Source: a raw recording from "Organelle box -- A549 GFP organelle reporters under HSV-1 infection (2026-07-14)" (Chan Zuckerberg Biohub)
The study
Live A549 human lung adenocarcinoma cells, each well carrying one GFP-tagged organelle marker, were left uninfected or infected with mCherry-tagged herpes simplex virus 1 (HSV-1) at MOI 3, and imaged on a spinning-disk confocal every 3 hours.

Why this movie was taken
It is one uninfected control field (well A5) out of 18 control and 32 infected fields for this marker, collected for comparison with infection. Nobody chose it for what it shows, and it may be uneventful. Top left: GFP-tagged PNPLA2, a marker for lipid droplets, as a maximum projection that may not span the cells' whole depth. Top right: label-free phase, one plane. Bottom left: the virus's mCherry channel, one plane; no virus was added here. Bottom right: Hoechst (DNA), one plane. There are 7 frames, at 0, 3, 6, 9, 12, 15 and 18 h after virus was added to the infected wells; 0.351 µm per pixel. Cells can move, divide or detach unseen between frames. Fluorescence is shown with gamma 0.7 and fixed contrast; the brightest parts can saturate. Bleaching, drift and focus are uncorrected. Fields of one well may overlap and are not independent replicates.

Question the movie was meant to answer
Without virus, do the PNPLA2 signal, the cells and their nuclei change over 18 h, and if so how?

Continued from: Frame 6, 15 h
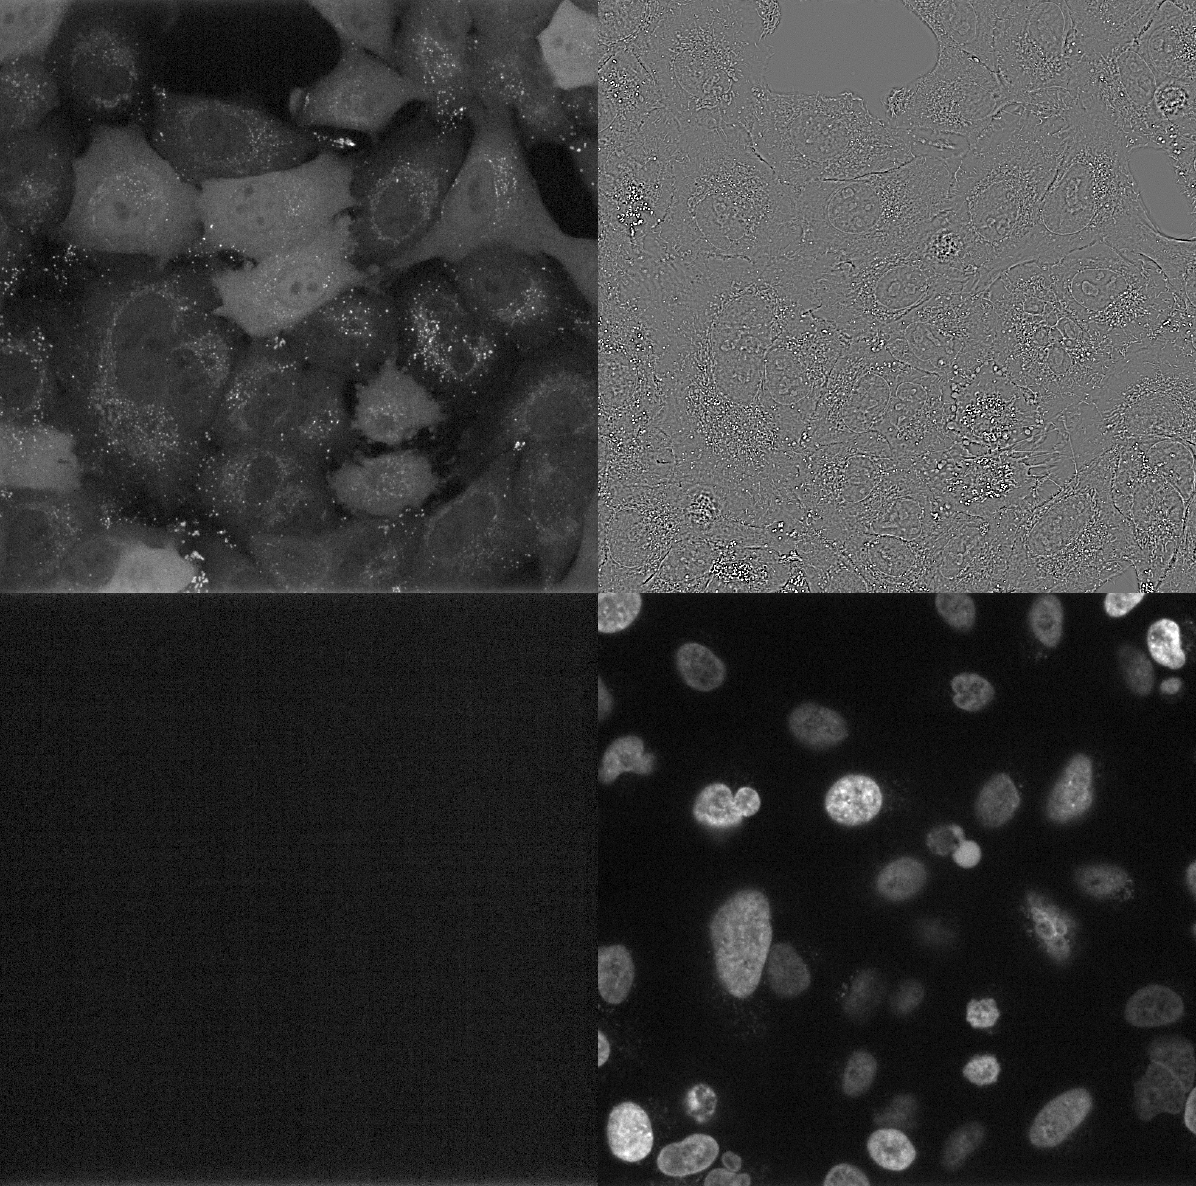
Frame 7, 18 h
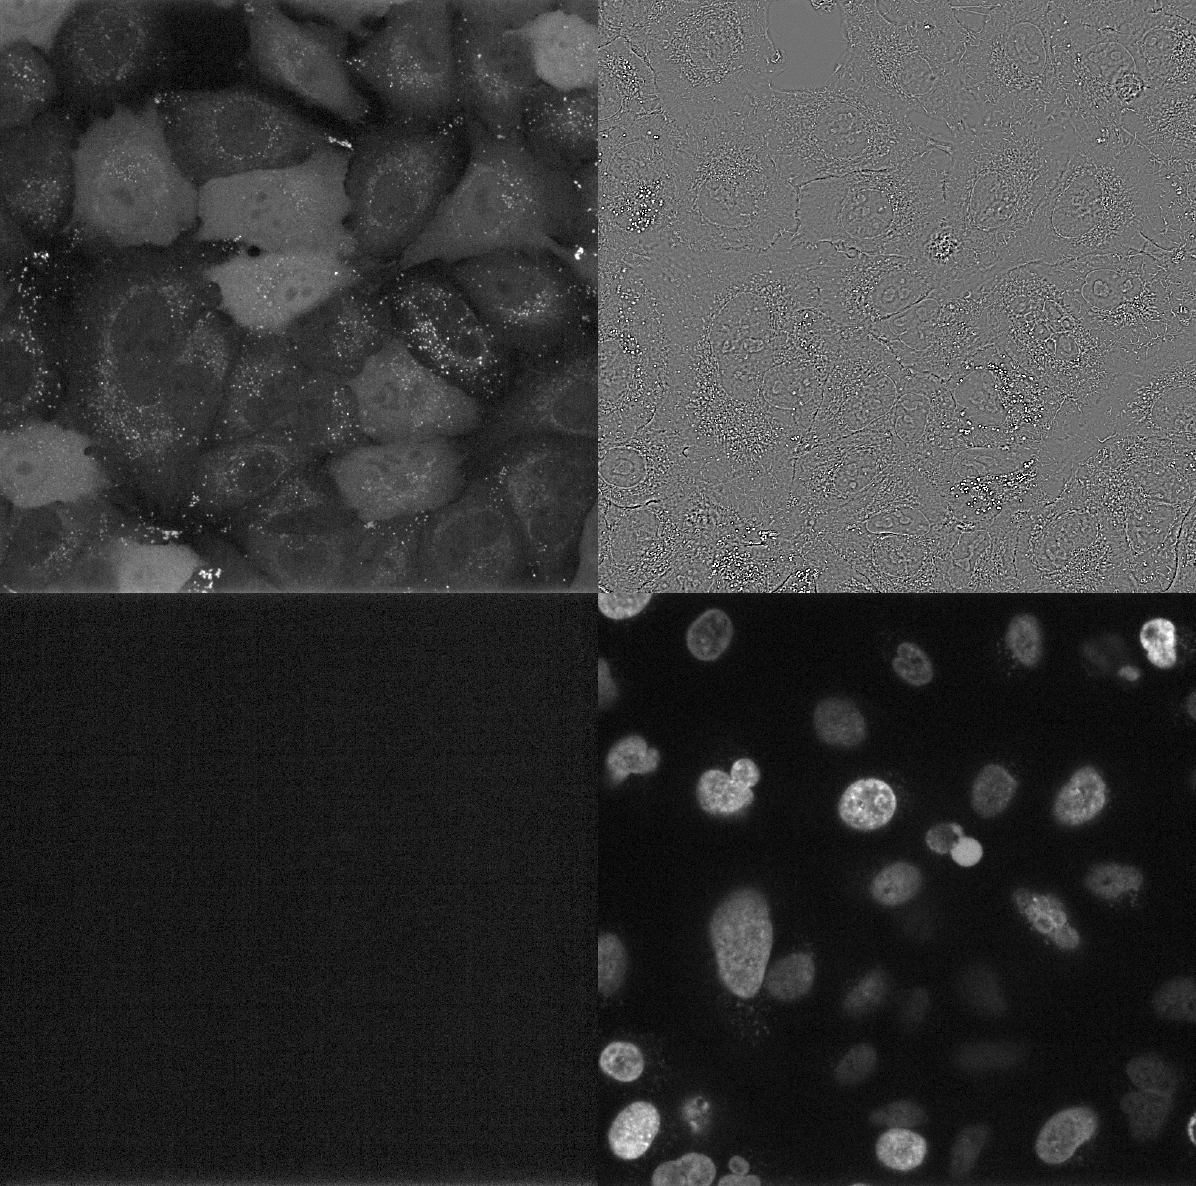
The two daughters have respread and returned to interphase, confirming the division inferred at 15 h. Phase shows broad, smooth nuclear outlines with nucleoli; their Hoechst signal is too faint for decondensation alone, so the nuclei must lie largely outside that plane. Their diffuse PNPLA2 signal has not fallen although the cells now cover clearly more area, so contraction alone does not explain it; enzyme released from droplets or newly made is possible. Refractile granules have collected along one side of each daughter, probably by microtubule transport, but PNPLA2 puncta follow them only weakly, least in the lower daughter. Many granules may therefore be droplets with little enzyme, or other organelles.

Across the field, PNPLA2 puncta remain much dimmer than at the start: their summed signal is about a third of that at 0 h, with little further change since 15 h. The cell with the fragmented nucleus is an exception, with puncta brighter than at 0 h.

Marginal cells have advanced until one opening is filled and the other is nearly so, leaving about 1% of the field open. The fragmented-nucleus cell remains flat, and the body with the DNA sphere persists. The clumped DNA near the large cell is dimmer but still present. Without virus, then, the cells migrate, divide and occasionally appear to die, while PNPLA2 fades from puncta through most of the field. mCherry stays blank.

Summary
These A549 cells kept migrating, dividing and rearranging their lipid-storage machinery without virus. PNPLA2, a triglyceride lipase, exchanges between a diffuse pool and droplet surfaces, so its puncta show where the enzyme gathers, not how much fat is burned. At 0 h, puncta were numerous and bright. Their summed signal fell by about 40% within 3 h, by half at 6 h and by about two thirds at 18 h, although bright clusters lasted at cell borders. The large cell gathered its dimming puncta beside the nucleus, while another held a ring of puncta over refractile granules until it loosened at 12 h.

Three divisions are likely: one near the spindle-shaped cell (condensed at 3 h, two nuclei by 6 h), the isolated cell (by 9 h) and the ringed cell (daughters at 15 h, respread at 18 h). Marginal cells closed the open space from about 29% to 1% of the field, with entry from outside and division adding cells. Three compact or granular bodies with collapsed or clumped DNA suggest occasional death; two were there from the first hours. One cell with a fragmented nucleus stayed flat throughout.

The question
Yes, all three change. PNPLA2 puncta dim across most of the field, fastest in the first 3 h, while the diffuse signal summed over the field holds level or rises slightly. Spot sharpness also holds, so blur or uniform bleaching is an unlikely main cause; enzyme release, droplet shrinkage or settling after handling could explain it, and incomplete depth remains a caveat. Three other control fields, one from this well and two from another, show the same decline (25–31% by 3 h, 45–67% by 18 h), so loss of puncta alone cannot be read as an effect of HSV-1. Cells spread and fill the gaps. Nuclei divide and decondense (3–9 and 15–18 h), but lobed nuclei are present from 0 h, and their sharpening after 0 h is probably focus. mCherry stays blank. Four fields from two wells indicate the direction but not a precise baseline.

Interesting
1. Refractile granules and PNPLA2 puncta matched closely in the ringed cell at 3–9 h, less at 15 h and weakly at 18 h, while the daughters' diffuse signal held as they spread. Division may release enzyme from droplets, or the granules may be mixed organelles. Confidence is low: one lineage, and depth may mislead. Test with a neutral-lipid dye, a perilipin marker and full stacks through mitosis.

2. The cell with the fragmented nucleus survived at least 18 h, and its puncta brightened while the field's dimmed. This suggests tolerated multinucleation or micronucleation, perhaps with altered droplet handling. Survival is well supported; the droplet link is weak. Test with lamin and caspase reporters, and compare puncta across many such cells.

3. Fine Hoechst specks lie outside several nuclei, in granular cytoplasm, here and in another control field. Beside the first dividing cell they were present before mitosis and beside a daughter afterwards, so faulty division need not have made them. They could be mitochondrial DNA, lysosomal dye, chromatin fragments or mycoplasma. Their presence is fairly certain, their identity unknown. Test with mitochondrial, lysosomal and cGAS markers plus mycoplasma PCR.

